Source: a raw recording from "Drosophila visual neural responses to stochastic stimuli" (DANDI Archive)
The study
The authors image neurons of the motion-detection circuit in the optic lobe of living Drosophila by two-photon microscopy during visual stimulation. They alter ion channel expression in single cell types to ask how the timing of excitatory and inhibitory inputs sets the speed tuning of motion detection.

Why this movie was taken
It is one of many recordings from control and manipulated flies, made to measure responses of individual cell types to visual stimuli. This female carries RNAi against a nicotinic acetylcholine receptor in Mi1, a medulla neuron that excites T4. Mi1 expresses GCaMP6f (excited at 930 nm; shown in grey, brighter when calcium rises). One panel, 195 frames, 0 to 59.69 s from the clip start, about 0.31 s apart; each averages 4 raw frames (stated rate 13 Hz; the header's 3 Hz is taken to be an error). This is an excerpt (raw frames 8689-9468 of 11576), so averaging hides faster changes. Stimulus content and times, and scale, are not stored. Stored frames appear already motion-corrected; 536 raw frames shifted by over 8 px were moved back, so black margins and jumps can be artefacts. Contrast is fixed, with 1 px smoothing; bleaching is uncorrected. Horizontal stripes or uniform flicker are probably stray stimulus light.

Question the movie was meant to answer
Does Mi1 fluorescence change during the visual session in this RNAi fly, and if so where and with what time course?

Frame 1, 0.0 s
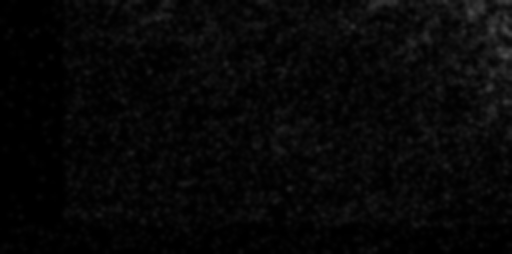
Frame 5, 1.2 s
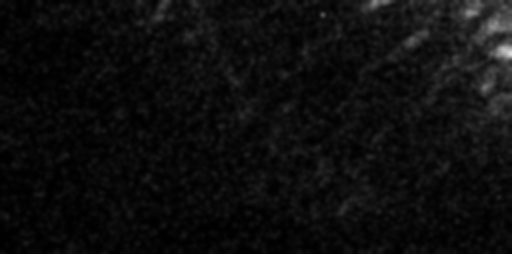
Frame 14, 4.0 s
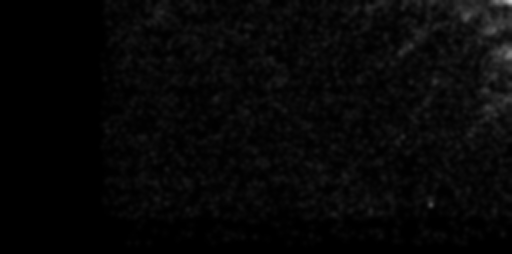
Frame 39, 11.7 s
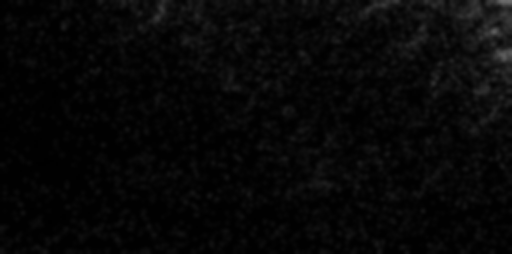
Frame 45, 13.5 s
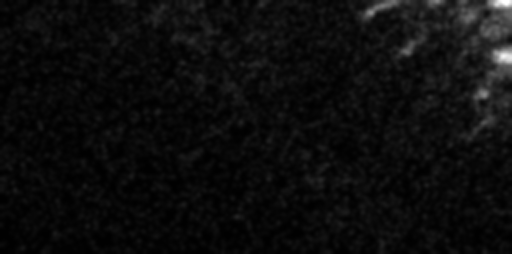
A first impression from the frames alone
Two sets of Mi1 neurites alternate on a cycle of about 10 s. Frames: the outer process and faint far neurites are bright near 0-4, 9-14, 20-24, 29.5-34, 40-44 and 50-54 s. The edge profile dominates between these times (4.9, 16.9, 35.7, 45.8, 54.5 s). The exchange keeps its timing after the field is redrawn in a shifted position at 27.7-28.0 s. Established: Mi1 has an antagonistic surround, so columns can have opposite signs under a patterned or local stimulus. Inference: Mi1 with the nicotinic receptor RNAi probably still follows a repeating stimulus, with columns in antiphase. Movement in depth locked to the stimulus could mimic this, and the stated period depends on the assumed 13 Hz rate.

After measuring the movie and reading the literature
Fly Mi1 neurites alternate with a 10-second stimulus
In one fly with a receptor knocked down in its Mi1 visual neurons, some branches brighten while others dim in a 10-second rhythm that matches stray light from the display, and one of five other flies, an unmanipulated control, shows the same opposition more clearly.

Movement in depth, the main alternative, cannot be tested: there is no red marker, z-stack or stimulus file.

Mi1 carries brightness increases to the motion detector T4. Here it expresses GCaMP6f and RNAi against a nicotinic receptor. The first reader saw an outer process and faint far neurites take turns with a bright edge profile about every 10 s. In common coordinates with local background removed, the outer process and three of four far spots are weaker in one half of a 10 s cycle in 6 of 6 cycles, and the top edge profile is stronger in 6 of 6. A second edge profile does not follow (2 of 6). Outer and edge traces correlate only weakly (about -0.2), and a harsh surrogate test gives p = 0.059. Maps from odd and even cycles agree (r 0.90), those from the two halves less well (0.76).

Faint frame-wide stripes, most likely projector light, are on for 5 s and off for 5 s. They occur in all six movies, faint in slo and partial in GluCl. The Mi1 changes follow this clock. They are not the light itself, since dark background falls while stripes are on.

In-plane movement does not explain it: in 22 and 25 matched frames the outer process still reads 6.8 against 19.5 and the edge 105 against 44. Movement in depth remains possible. Border corrections differ between halves, and in-plane position shifts with the clock in four of the five other movies.

Two clear opposite sets recur in 1 of 5 other movies, an unmanipulated control: 5 of 5 cycles in five regions, up to 2.3-fold, where the measured shift would change brightness by about 1%. Both other nAChR-RNAi flies change with one sign only, GluCl is unclear and slo shows nothing. The effect therefore does not need the knockdown, whose success was not checked.

Processing could contribute. Averaging four frames hides faster events and blends frame 91; registration and black margins affect border pixels; a single plane cannot exclude depth changes; and one 60 s excerpt gives only six cycles. Averaging and excerpting would not by themselves produce opposite signs tied to an independent clock.

Seen: opposite fluorescence changes locked to the clock. Inferred: calcium. Untested: why the sign differs, whether by display border or antagonistic surround. The nearest opened paper, PMC10256145, shows that surround contrast suppresses Mi1's centre response; what remains new is the map of opposite slow changes, in two flies. The source paper could not be read. Folding all raw frames on the stripe clock, and imaging new flies with a red marker, would decide it.

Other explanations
1. Stimulus-locked movement in depth or tilt (about 22% here, about 10% in the control). NOT TESTABLE here. For: left-border correction is larger in the stripe half (p 0.001 before, 0.02 after the redraw), haze changes too, and the edge set is cut by the border. In-plane position depends on phase in 4 of 5 other movies: control dy p 1.7e-7 and dx p 2.0e-6 (about 0.5 px), nAChR 399 dy p 2.3e-6, nAChR 427 dx p 0.002, GluCl dx p 2e-5. Mean-image sharpness in the control changes with phase (left 0.122/0.112, right 0.251/0.276), which either brightness or focus could give. Against: no phase difference in main (p 0.96, 0.83, but SD 3-4 px); matched frames keep the full effect in main and control; a bright in-between process (proc2) stays visible in both halves.
2. In-plane movement or registration artefact (about 3%): against, matched frames and regression.
3. Additive stray light (<3%): against, dark background falls in the stripe half and effects have both signs.
4. Intrinsic oscillation (about 3%): against, it follows the clock.
5. Surround versus differently stimulated or off-screen columns: both inside the best explanation, not separable without the stimulus file.

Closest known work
Nearest opened: PMC10256145 (passages): Mi1 GCaMP6f; contrast in the surround suppresses the response to a central step. Same: cell, indicator, surround can lower Mi1 response. Differs: centre response suppressed; the passages read show no opposite-sign change of neurites over a 5 s/5 s cycle.
PMC13211874 (passages): Mi1 GCaMP6f; transient then plateau to full-field flashes, receptive fields from noise bars, cites centre-surround in medulla cells. Differs: no map of neurites in antiphase in the passages read.
Not opened, abstracts only: PMC8371135 (contrast opponency, OFF pathway), PMC8891015 (T4 and its inputs). Tried, unavailable: PMC4243710, PMC7003801.
Left as new: only the map of opposite slow changes, in 1 nAChR-RNAi fly and 1 control fly.

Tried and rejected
- Bright-pixel traces in the original coordinates of main: no 10 s peak (0.00 at 10 s), because the redraw changes which pixels are bright; replaced by common coordinates.
- Stray light as cause: wrong sign.
- Effect specific to the RNAi: control shows it, 0 of 2 other nAChR flies show both signs.
- GluCl as a repeat: not above wrong periods.
- slo as a repeat: no effect (odd/even map r -0.63).
- Surrogate p = 0.059, kept in the report.
- First shift script failed on a library argument, redone.
- nAChR 399: a few 'up' pixels in odd cycles did not hold (mean 0.02 in even cycles).

